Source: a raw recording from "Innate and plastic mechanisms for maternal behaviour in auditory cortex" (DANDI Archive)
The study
Mouse pups away from the nest emit ultrasonic distress calls, and virgin females can learn to retrieve them while co-housed with a mother and litter. The authors imaged calcium in excitatory or inhibitory neurons of female auditory cortex during pure tones, recorded pup calls and calls morphed in tempo. They ask how much of the cortex's sensitivity to calls is innate, and how experience and oxytocin shape it.

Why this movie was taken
It is one recording of many, made to compare neural responses across calls and animals; it was not chosen for what it shows. The female (C57BL/6) is a pup-experienced, co-housed virgin; right auditory cortex in vivo. Prototypical calls (most common interval between syllables) were played; sound times are not stored. One grey panel: a calcium indicator (type not recorded) in excitatory neurons; a cell brightens as calcium rises with firing. The clip is 230 frames, about 0.26 s apart, 0 to 58.62 s, from raw frames 344-577 of 1220. Centred running mean of 5 frames (1.3 s) and slight smoothing, so brief events are blurred; fixed contrast, gamma 0.85. No motion or bleaching correction; fine flicker is photon noise. Scale not recorded; view may be rotated or mirrored.

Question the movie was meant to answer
Do excitatory neurons change brightness while prototypical calls are played, and if so which ones, when and for how long?

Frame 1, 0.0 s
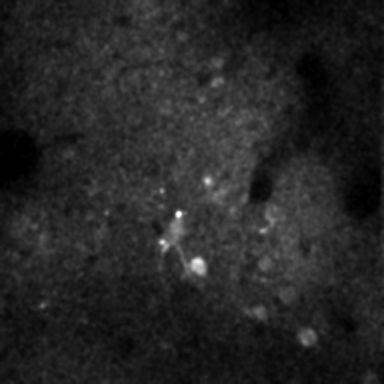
Excitatory neurons of auditory cortex receive sound information from the thalamus and from neighbouring neurons, and local inhibition shapes when they fire. Spikes open voltage-gated calcium channels; the indicator binds the incoming calcium and brightens, then dims over roughly a second as calcium is pumped out or buffered. Pup calls are trains of syllables, and this experiment asks which neurons fire to trains at the most common tempo in a female that has lived with pups.

Only a few cell bodies stand out from a diffuse glow, probably unresolved dendrites and axons carrying the indicator. Blood vessels, which hold no indicator, leave dark gaps. One compact soma is by far the brightest; beside it, thin processes run to a dimmer, elongated body with two very bright spots at its margins, perhaps swellings or debris. Whether these structures belong to one cell is unclear. A more distant soma forms a ring with a dimmer centre, as expected when indicator is kept out of the nucleus, whereas the brightest soma looks filled, which can mean heavy expression or poor health as well as high calcium.

A single frame cannot separate expression from firing, so this is only the baseline; responsiveness must show as a rise and decay.

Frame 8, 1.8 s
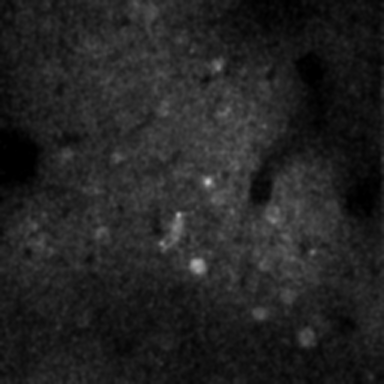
Several excitatory neurons and processes are probably clearing calcium after activity that began before the clip. Between 0 and 1.8 s the brightest soma loses about a third of its signal without moving, the two bright spots on the elongated body lose about half or more, and the distant ring-shaped soma dims too. The thin process reaching toward the brightest soma and a curved bright process by a vessel-side soma fade with them, leaving that soma as a plain ring.

The tissue itself appears to stay at one depth: the small dark gaps, probably capillaries or unlabelled cells, keep their pattern and the vessel stays in place. A change confined to a few structures against an unchanged background fits falling calcium better than a moving brain. Small axial shifts remain possible, and they matter most for thin processes; somata about 10 µm wide change little when displaced by a few micrometres (PMC7318612).

The first frame is therefore a poor resting baseline for another reason: some cells were already active in it.

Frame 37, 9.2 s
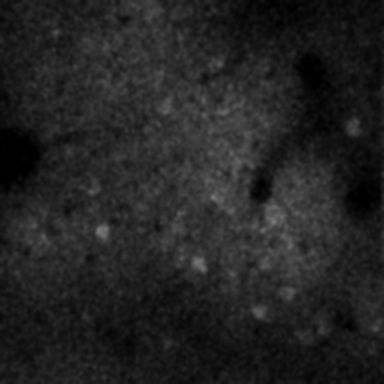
One excitatory neuron, well to the side of the elongated body, has probably fired a burst: its soma is a faint ring until about 5.6 s, rises by 6.4 s, peaks near 7.2 s and loses about half of its signal by 9.2 s. A fast rise and slower decay in one place, while its neighbours do not brighten, fits calcium entering during spikes and then being cleared. Without sound times, a call response cannot be told from spontaneous firing.

Just before its peak, around 5.4 to 6.2 s, several small spots light up and vanish, some beside the vessel-side soma, and the diffuse glow of dendrites and axons rises by a few per cent. This is probably a brief bout of wider activity. By 9.2 s another soma, at the edge of a vessel, has appeared, a second candidate whose decay is still to be seen.

Elsewhere calcium probably keeps falling: the elongated body dissolves, the originally brightest soma drops to about a third of its opening signal, the distant ring loses its form, and a compact spot near the vessel, bright at the start, fades. The pattern of dark gaps holds, so the tissue has probably not drifted.

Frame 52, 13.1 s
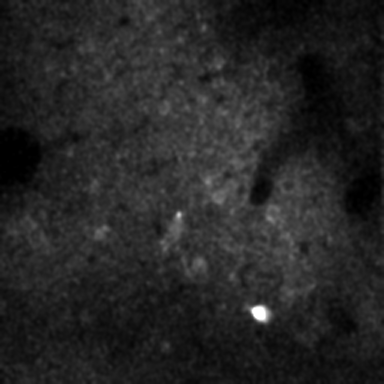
A second excitatory neuron has probably fired a strong burst. Its soma, dim in the opening frame and farther from the elongated body than the soma that was brightest then, climbs from a faint patch at 11.3 s to saturation by 12.3 s and stays there at 13.1 s. It had been visible but dim for 11 s in the same place, so heavy expression or poor health cannot explain the jump, although no decay is visible yet.

The elongated body and a bright marginal spot return as well, but their half-rise comes near 12.8 s, almost a second after this soma's. The dark gaps and the vessel-side ring keep their form, so these are probably later calcium rises in nearby processes rather than a change of depth. The first soma, near the elongated body, is still a dim ring, with a thin process beside it.

The vessel-edge candidate from 9.2 s fades over about two seconds in place, which completes a plausible calcium event. The earlier burst neuron also dims, but settles on a low plateau that lasts to about 6 s after its peak; this is long for one short burst, so a few further spikes or slow clearance may contribute.

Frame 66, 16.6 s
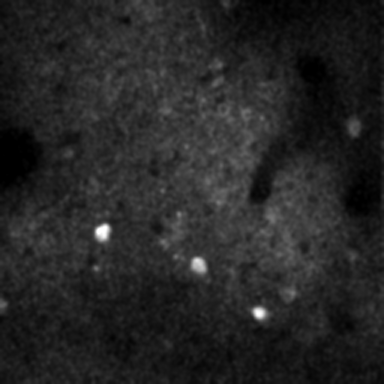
Two more bursts probably follow, so three excitatory neurons have now fired one after another. The first neuron, just below the elongated body, brightens as a ring at 13.3 s, is saturated by about 14 s, then dims gradually and remains bright at 16.6 s. Faint thin processes show around it near the peak, possibly its dendrites. The third neuron, to the far side of the elongated body, the earlier burst candidate, stays dim until 14.8 s, is rising at 15.4 s and is very bright by 16.1 s; a second rise supports its firing repeatedly.

Near 14.3 s the diffuse glow of dendrites and axons is about a tenth brighter than at 11 s, while the elongated body and its marginal spots peak and then fade. The vessel-edge soma also rises again, from 14.3 to 15.9 s. The dark gaps do not shift, so a bout of local activity explains this better than focus.

The second neuron holds saturation until about 16 s and then starts to dim, adding the decay its burst lacked. The three rises are spaced about 2 s apart, longer than the averaging window. Slow decays suggest continued spiking or slow calcium clearance. Staggered firing could follow calls or be spontaneous.

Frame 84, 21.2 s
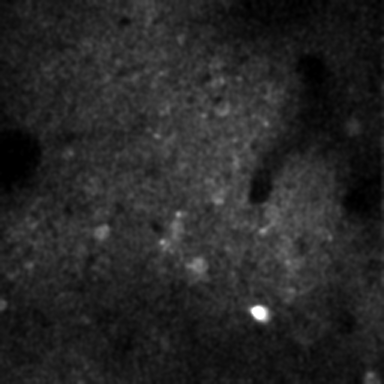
Three excitatory neurons are probably clearing calcium after their bursts, and one of them then fires again. From 16.6 to 19.7 s the first neuron, below the elongated body, the second, farther away, and the third, on the far side, all dim steadily with no new rise and little change in outline. Each loses roughly a third to a half of its signal over about 3 s, slow for one short burst, so a few further spikes or slow clearance could be prolonging the decay.

The second neuron's soma then turns round abruptly after 19.7 s and is saturated by 20.5 s. The elongated body and its two marginal spots rise too, but their half-rise comes later, between about 20.7 and 21.3 s. This repeats the order seen near 12 to 13 s, soma first and the elongated body next, in tissue whose dark gaps keep the same pattern. A return to an earlier depth would bring both back together, so successive calcium rises are more likely; shared input, arousal or sound could link them.

The first neuron keeps dimming and looks patchy by 21.2 s, with a short process beside it. The diffuse glow rises slightly as the elongated body returns.

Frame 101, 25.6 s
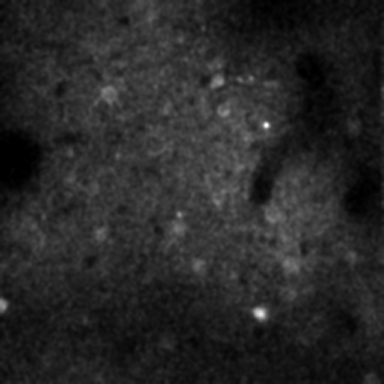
The elongated body and the second neuron are probably both clearing calcium, while other small structures switch on. The elongated body and its upper marginal spot peak near 22 to 23 s and fade over about 3 s. The second neuron's saturated core already shrinks by 22.8 s and its soma keeps dimming to 25.6 s. Because the dark gaps and the vessel stay in register, this reads as calcium decay rather than drift. A ring-shaped soma near the vessel's end shows only around 22.8 to 23.6 s, too briefly to judge.

Around 24 s a compact spot beside the upper part of the vessel, faintly present before, brightens sharply and peaks near 25 s, as a row of small beads nearby peaks and starts to fade. These are probably active swellings or dendrites, though a small shift in focus could also reveal such thin structures.

By 25.6 s a wider event is starting: the diffuse glow of dendrites and axons has risen by about a tenth within half a second, a distant soma with short radiating processes has emerged, and the soma beside the beads has brightened. All are firing candidates, but none has yet shown a decay.

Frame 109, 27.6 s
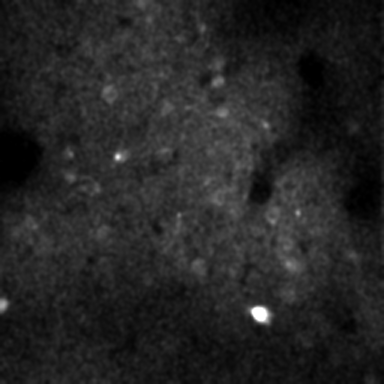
A brief bout of activity probably sweeps through this patch of cortex, with the second neuron firing within it. The diffuse glow, which pools many dendrites and axons, rises by about 17% and peaks near 26.1 s, then is back close to its earlier level by 27.6 s. The second neuron's soma changes little until 25.9 s, rises steeply by 26.4 s, saturates by about 26.9 s and stays there without moving. The elongated body does not return with it.

Within the same second the soma beside the beads peaks near 26.1 s, the distant soma with radiating processes brightens and begins to fade, and two compact spots appear by 26.4 s, one beyond the vessel's end and one far across the field. The first spot fades by 27.6 s while the other persists. The dark gaps keep their pattern and the tissue hardly moves sideways, so shared input explains this better than focus. In visual cortex such pooled signals follow a stimulus more reliably than single cells do (PMC5519560), but they also fluctuate without one, so a call, arousal or a spontaneous event could each be the cause. The second neuron's decay is still to be seen.

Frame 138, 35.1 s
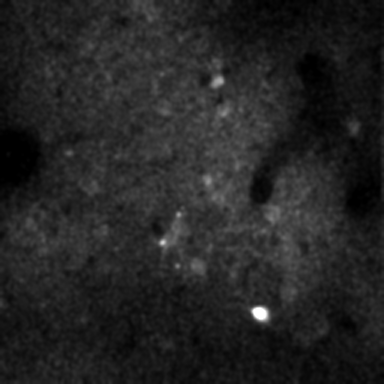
The second neuron probably clears calcium after its burst and then fires again. Its soma stays in place while its saturated core shrinks from 27.6 to 31.2 s, supplying the decay that was missing, then enlarges by 32.5 s and remains saturated. As near 12 and 20 s, this rise comes before the elongated body's, whose half-rise falls near 33.3 s; by 33.8 s it is clear with both marginal spots, the lower now brighter than the upper. The dark gaps hold their pattern, so these are probably separate calcium rises in sequence. Because the core saturates, spike number and true decay rate cannot be judged.

The compact spot far across the field fades over about 2 s. The one beyond the vessel's end brightens again near 30.5 s and is gone by 32.5 s, and its second rise comes with a modest rise of the diffuse glow. Another compact spot, close to the vessel and bright in the opening frame, rises near 32 s. Recurrence in place fits active swellings or dendrites.

The soma beside the former bead row reappears by 33.8 s and is very bright near 35 s. It also brightened with the elongated body near 14 and 22 s, so the two may share input.

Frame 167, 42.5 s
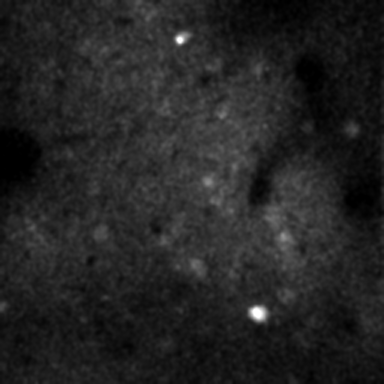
The second neuron probably clears calcium for about 6 s and then fires again. Its soma dims steadily from 35.1 to 41.2 s, losing its saturated core, then brightens abruptly, reaching half its rise by about 42.2 s. Meanwhile the elongated body fades by 37.6 s, returns weakly by 39.9 s and is almost gone at 42.5 s, so the two signals are independent here. The tissue keeps its depth until about 42.5 s, judging by the dark gaps.

The first neuron, below the elongated body, becomes a clear ring at 39.9 to 40.4 s and then fades, together with a small spot beside it. This is probably a small calcium event, seen as a ring because the nucleus holds little indicator. The soma beside the former bead row loses most of its signal by 36.3 s, giving its rise a clean decay in place and strengthening the case that it fired.

A distant compact structure, faint at 41.2 s, is intense by 42.2 s, as a patch beyond the vessel's end also brightens. These rises come within a second of the second neuron's, but without a clear rise in the diffuse glow, so they could reflect shared input to a few cells or chance; decays are still needed.

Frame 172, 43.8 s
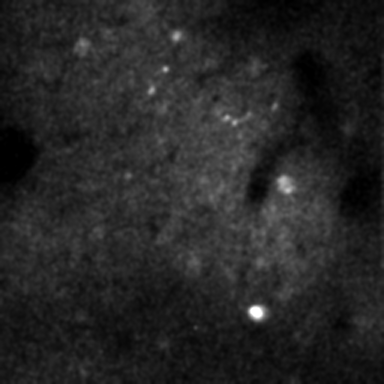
The brain has begun a real movement, so the same neurons are now being cut at a different level. From about 42.7 s the pattern of dark gaps starts to change across the whole field, several faint somata fade together, and the vessel and bright somata slide the same way. Movements of several micrometres in depth can occur in head-fixed, behaving mice (PMC7318612). The second neuron probably still holds high calcium from the burst that began by 42.5 s, because its core stays saturated and widens slightly.

The companion rises seen at 42.5 s came before this movement, so they may well have been firing, but their loss cannot be read as calcium decay: the distant compact structure dims and loses its tail, and the patch beyond the vessel's end fades, while the plane is changing.

A patchy soma beside the vessel brightens steadily from 42.7 s, in step with the movement, so it is more probably entering the plane than firing. From 43.3 s a thin process near the vessel sharpens into a row of beads, probably swellings along one neurite, and two spots farther away strengthen from 43.0 s; these too may simply have come into focus.

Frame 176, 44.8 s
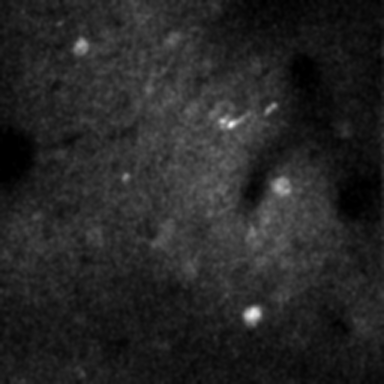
The tissue is probably still moving in depth, and this now limits what can be said about the second neuron's calcium. Its soma stays saturated until about 44.3 s, then loses most of that core by 44.8 s and becomes lobed. Calcium may have begun to clear, but this drop is much faster than the roughly 6 s decline before 41.2 s and comes with a new outline, so a different slice through the cell is the better explanation.

Other structures change together in opposite directions, as a focus shift predicts. The distant compact structure and the two spots near it fade out, while another distant soma sharpens and a faint ring emerges beside the beads. The beads themselves merge into two roughly aligned segments, probably one neurite crossing the plane obliquely; this weakens the case for local firing. The vessel-side soma becomes rounder and slightly dimmer, so it offers no clean decay.

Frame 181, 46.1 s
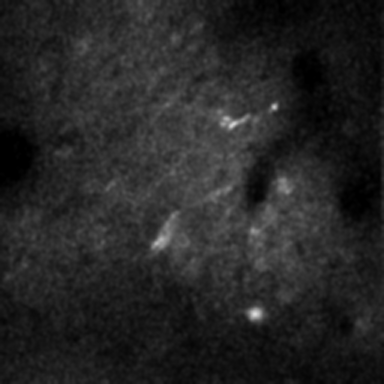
The tissue is probably moving farther from its usual depth, so little here can be credited to firing. The pattern of dark gaps matches the earlier plane less at 46.1 s than it did at 44.8 s. A body where the elongated one lay appears quickly between 45.1 and 45.3 s, then sharpens into a tapered form by 46.1 s, brighter at its blunt end and without the two marginal spots, as expected of the same neuron, or a neighbour, cut at a new level. A faint small ring emerges beside it and a thin neurite appears next to the vessel, while the distant soma fades almost entirely and the vessel-side soma turns dim and patchy. Gains and losses together fit a new plane better than shared input.

The second neuron's soma keeps shrinking and dimming, with faint lateral extensions by 46.1 s. Calcium clearance may contribute; a slice nearer the cell's edge could look the same.

The two aligned segments break into dots around 45.3 s, and the outer one condenses into a single spot. This supports an oblique neurite with swellings, not evidence that it is firing. The diffuse glow also rises near 45.6 s, but movement makes that unreadable.

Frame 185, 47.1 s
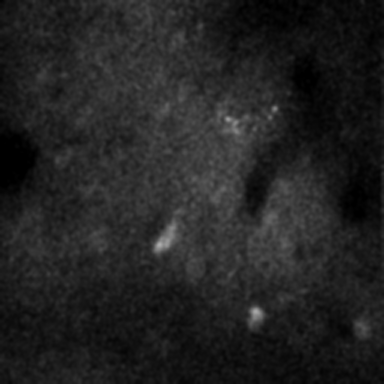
The tissue is probably still passing through new depths, so these excitatory neurons give no clear new firing response. The beaded neurite thins and breaks into fading dots by 47.1 s, while the thin process beside the vessel shortens, curls and disappears. Over the same second, a soma beyond the second neuron strengthens from about 46.3 s, and a faint round soma emerges below the tapered body. The vessel-side soma fades along with the nearby neurites, so its loss is not a clean calcium decay.

The second neuron's soma dims further and becomes two-lobed. Calcium clearance may continue, but the changing outline points to a different slice of the cell.

The tapered body briefly shows a thin extension from its narrow end near 46.6 to 46.8 s, then shortens. It could be a neuron tapering into a dendrite. Its marginal spots remain absent, which fits a plane still away from the usual one.

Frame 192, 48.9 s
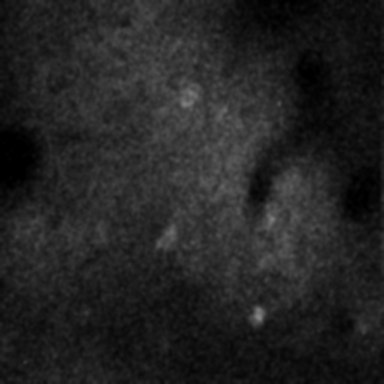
The tissue is probably at its farthest from the usual depth so far, and most of the earlier structures have left the plane, so no excitatory neuron gives a clean response. The pattern of dark gaps matches the earlier plane least near 48 s. The beaded neurite is nearly gone by 48.1 s, along with the faint round soma below the tapered body. The soma beyond the second neuron also fades; its rise and fall since 46.3 s could be a small calcium event, but its timing matches the focus change too closely to count.

The tapered body loses its brighter blunt end, becomes an even rod by 48.4 s and then a faint wedge by 48.9 s, as expected if the plane is leaving it.

From 48.4 s a ring-shaped soma emerges beyond the vessel and a small patch beside the vessel's end brightens. Both are weak firing candidates until a decay appears in place. The second neuron's soma is smaller and about a third dimmer than at 47.1 s, and the brighter part shifts within it, so falling calcium and a different slice cannot be told apart.

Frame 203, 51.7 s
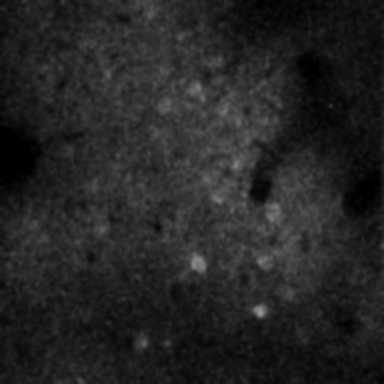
The tissue returns to its usual depth, and the first neuron, below the fading elongated body, may have fired a burst meanwhile. By about 51.7 s the vessel's gap is oval again, the small dark gaps nearly match the plane held before 43 s, and several faint somata have come back, while the elongated body has vanished.

The first neuron's soma, absent at 48.9 s, is faint at 49.4 s and bright by 50.2 s, when the plane is still displaced, so its rise alone could be a soma entering focus. But it holds until about 51.2 s, and at 51.7 s, almost back at the usual depth and already dimming, it is still about half as bright again as before the movement. That excess favours a modest burst in the cell that also fired near 14 s.

The patch beside the vessel's end resolves into a ring-shaped soma, so focus explains that candidate; the ring beyond the vessel loses its form as it fades, so it gives no clean decay either. The second neuron's soma dims until about 50 s, then becomes rounder and brighter by 51.7 s; a small burst or simply the restored plane could do this.

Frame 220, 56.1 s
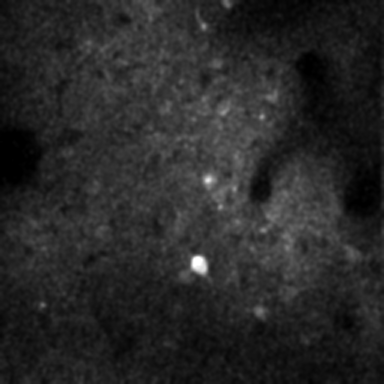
The first neuron, below where the elongated body lay, probably fires another burst. Its soma dims slightly by 52.5 s, rises by 53.2 s and saturates by 53.8 s, without moving and with no return of the elongated body. Its core shrinks a little by 55.3 s and enlarges again at 56.1 s, as if calcium began to clear before more spikes arrived, although saturation hides the true size of both changes. The second neuron, which dominated most of the time since 12 s, stays dim and loses calcium slowly in place over the same seconds, so the two cells fire independently here.

The tissue is steady again, so brief appearances deserve more weight: a thin ring-shaped soma and a distant one both peak near 53.8 s and are nearly gone by 55.3 s, and may be small calcium events.

The compact spot near the vessel, the one bright in the opening frame, rises near 53.8 s, fades, then flares at 56.1 s with small beads around it. The diffuse glow is brightening by about a tenth at the same moment and a curved neurite appears far away, so a wider bout of activity is probably starting.

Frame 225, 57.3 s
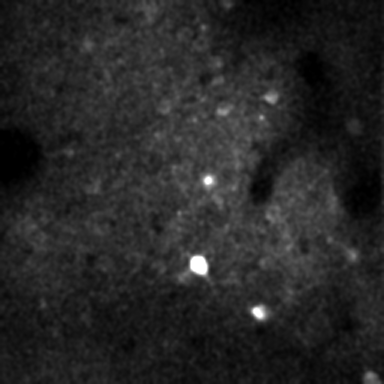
A wider bout of activity probably passes through the tissue, and the second neuron fires at its end. The diffuse glow of dendrites and axons peaks near 56.3 s, about a tenth above its level at 55 s, and is almost back by 57.3 s. Beads and spots around the vessel, a soma beside it and small somata toward the field's edge brighten at about the same time, and the pattern of dark gaps does not change. As near 26 s, this fits shared input from sound, arousal or spontaneous network activity better than a change of focus.

The first neuron, part-saturated at 56.1 s, fills by 56.6 s and then holds, so more spikes probably arrived before its earlier calcium had cleared. The second neuron stays a dim patch until about 56.6 s, then climbs steeply to saturation by 57.3 s, about a second after the diffuse glow peaks. It rises in place without the elongated body returning, which favours a burst, although its decay is still to be seen.

The compact spot near the vessel brightens by 56.6 s and stays bright while the beads around it fade. It may therefore be a thick dendrite or small part of a soma rather than one of those beads.

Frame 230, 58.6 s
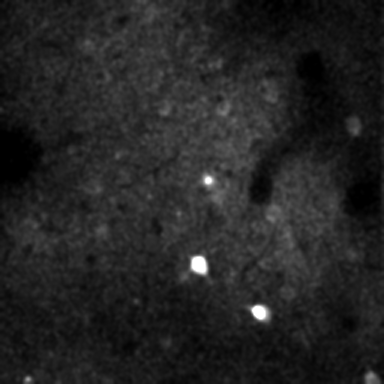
The second neuron probably completes its calcium rise. Its saturated core fills most of the soma by about 57.9 s, then changes little, and a short process, probably the base of a dendrite, shows from 58.1 s. The 1.3 s averaging stretches such a rise, so the real onset may be faster. The first neuron, below the elongated body's former position, stays saturated and narrows only slightly, with thin processes at its margin, and the compact spot near the vessel stays bright; neither gives a clear decay.

The bout of wider activity is over: the diffuse glow falls below its level at 55 s, which lets thin dark lines, probably capillaries, stand out. A bright soma near the vessel fades to a ring in place, which reads as calcium clearing, while another at the vessel's far edge brightens, as it has done several times before. No change of depth is evident.

The clip ends before either burst decays. A few neurons, these two most convincingly, probably fire repeatedly with rises lasting seconds, but without sound times they cannot be called responses to pup calls.

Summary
Sound-driven and local inputs make excitatory cortical neurons spike; calcium enters, the indicator brightens, and clearance dims it. Here a few neurons brightened strongly and repeatedly, each on its own schedule, while most changed little. The pattern of small dark gaps, which does not depend on firing, stayed the same from 0 to about 42.5 s and from about 52 s to the end, so most changes there are probably calcium. The exception is 43 to 51 s, when the brain moved sideways and in depth and no response can be read cleanly.

The first neuron, just below the elongated body, is bright at 0.0 s, saturates near 14 s, probably rises near 50 s, and saturates again near 54 s and from 56 s to the end. The second, farther away, is dim until 11.3 s and saturates near 12.3, 20.5, 26.9, 32.5, 42.5 and 57.3 s. The third, on the elongated body's far side, peaks near 7.2 and 16.4 s. The elongated body itself rises near 13.8, 22.5 and 34 s. Decays often last several seconds, suggesting continued spiking or slow clearance.

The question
Partly. Some excitatory neurons do change brightness, most convincingly these three. The best evidence is the sequence from 12 to 16 s, when the second, first and third neurons rise about 2 s apart, each in place, while the tissue around them keeps its pattern. At 42.5 s, of the first two only the second is bright, at 54 s only the first, and at 58.6 s both. High calcium lasts from about a second to more than ten seconds, blurred by averaging and clipped by saturation. Without sound times, the movie cannot show that calls caused any rise. Responses to natural sounds can be sparse and vary widely between neighbours in sensory cortex (PMC5830453), so silent neighbours are not surprising. Small focus shifts could still mimic activity in the thinnest processes.

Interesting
1. The second neuron rises again after roughly 6 to 15 s, mostly without the first. It could follow call presentations with occasional failures, or burst spontaneously. I am confident of the recurrence and unsure of the cause. Sound timestamps, silent trials and other call tempos would test it.

2. The diffuse glow of dendrites and axons rises briefly by about a tenth or more near 14, 26 and 56 s, with spots and some somata brightening at about the same time. This could be sound-driven input, arousal or spontaneous network activity. I am confident of the last two events at least, and unsure of the cause; call times with pupil and movement recording across all 1220 frames would separate them.

3. The second neuron's rises near 12, 20 and 32 s each precede the elongated body's by about a second. A shared input with different delays, or chance, could explain it; my confidence is low. A compact spot near the vessel, bright at 0.0 s, rising near 32, 36 and 41 s and flaring from 56 s, may be an active dendrite or small soma. Fast volumetric imaging with a calcium-insensitive second fluorophore would confirm depth and trace parent cells.

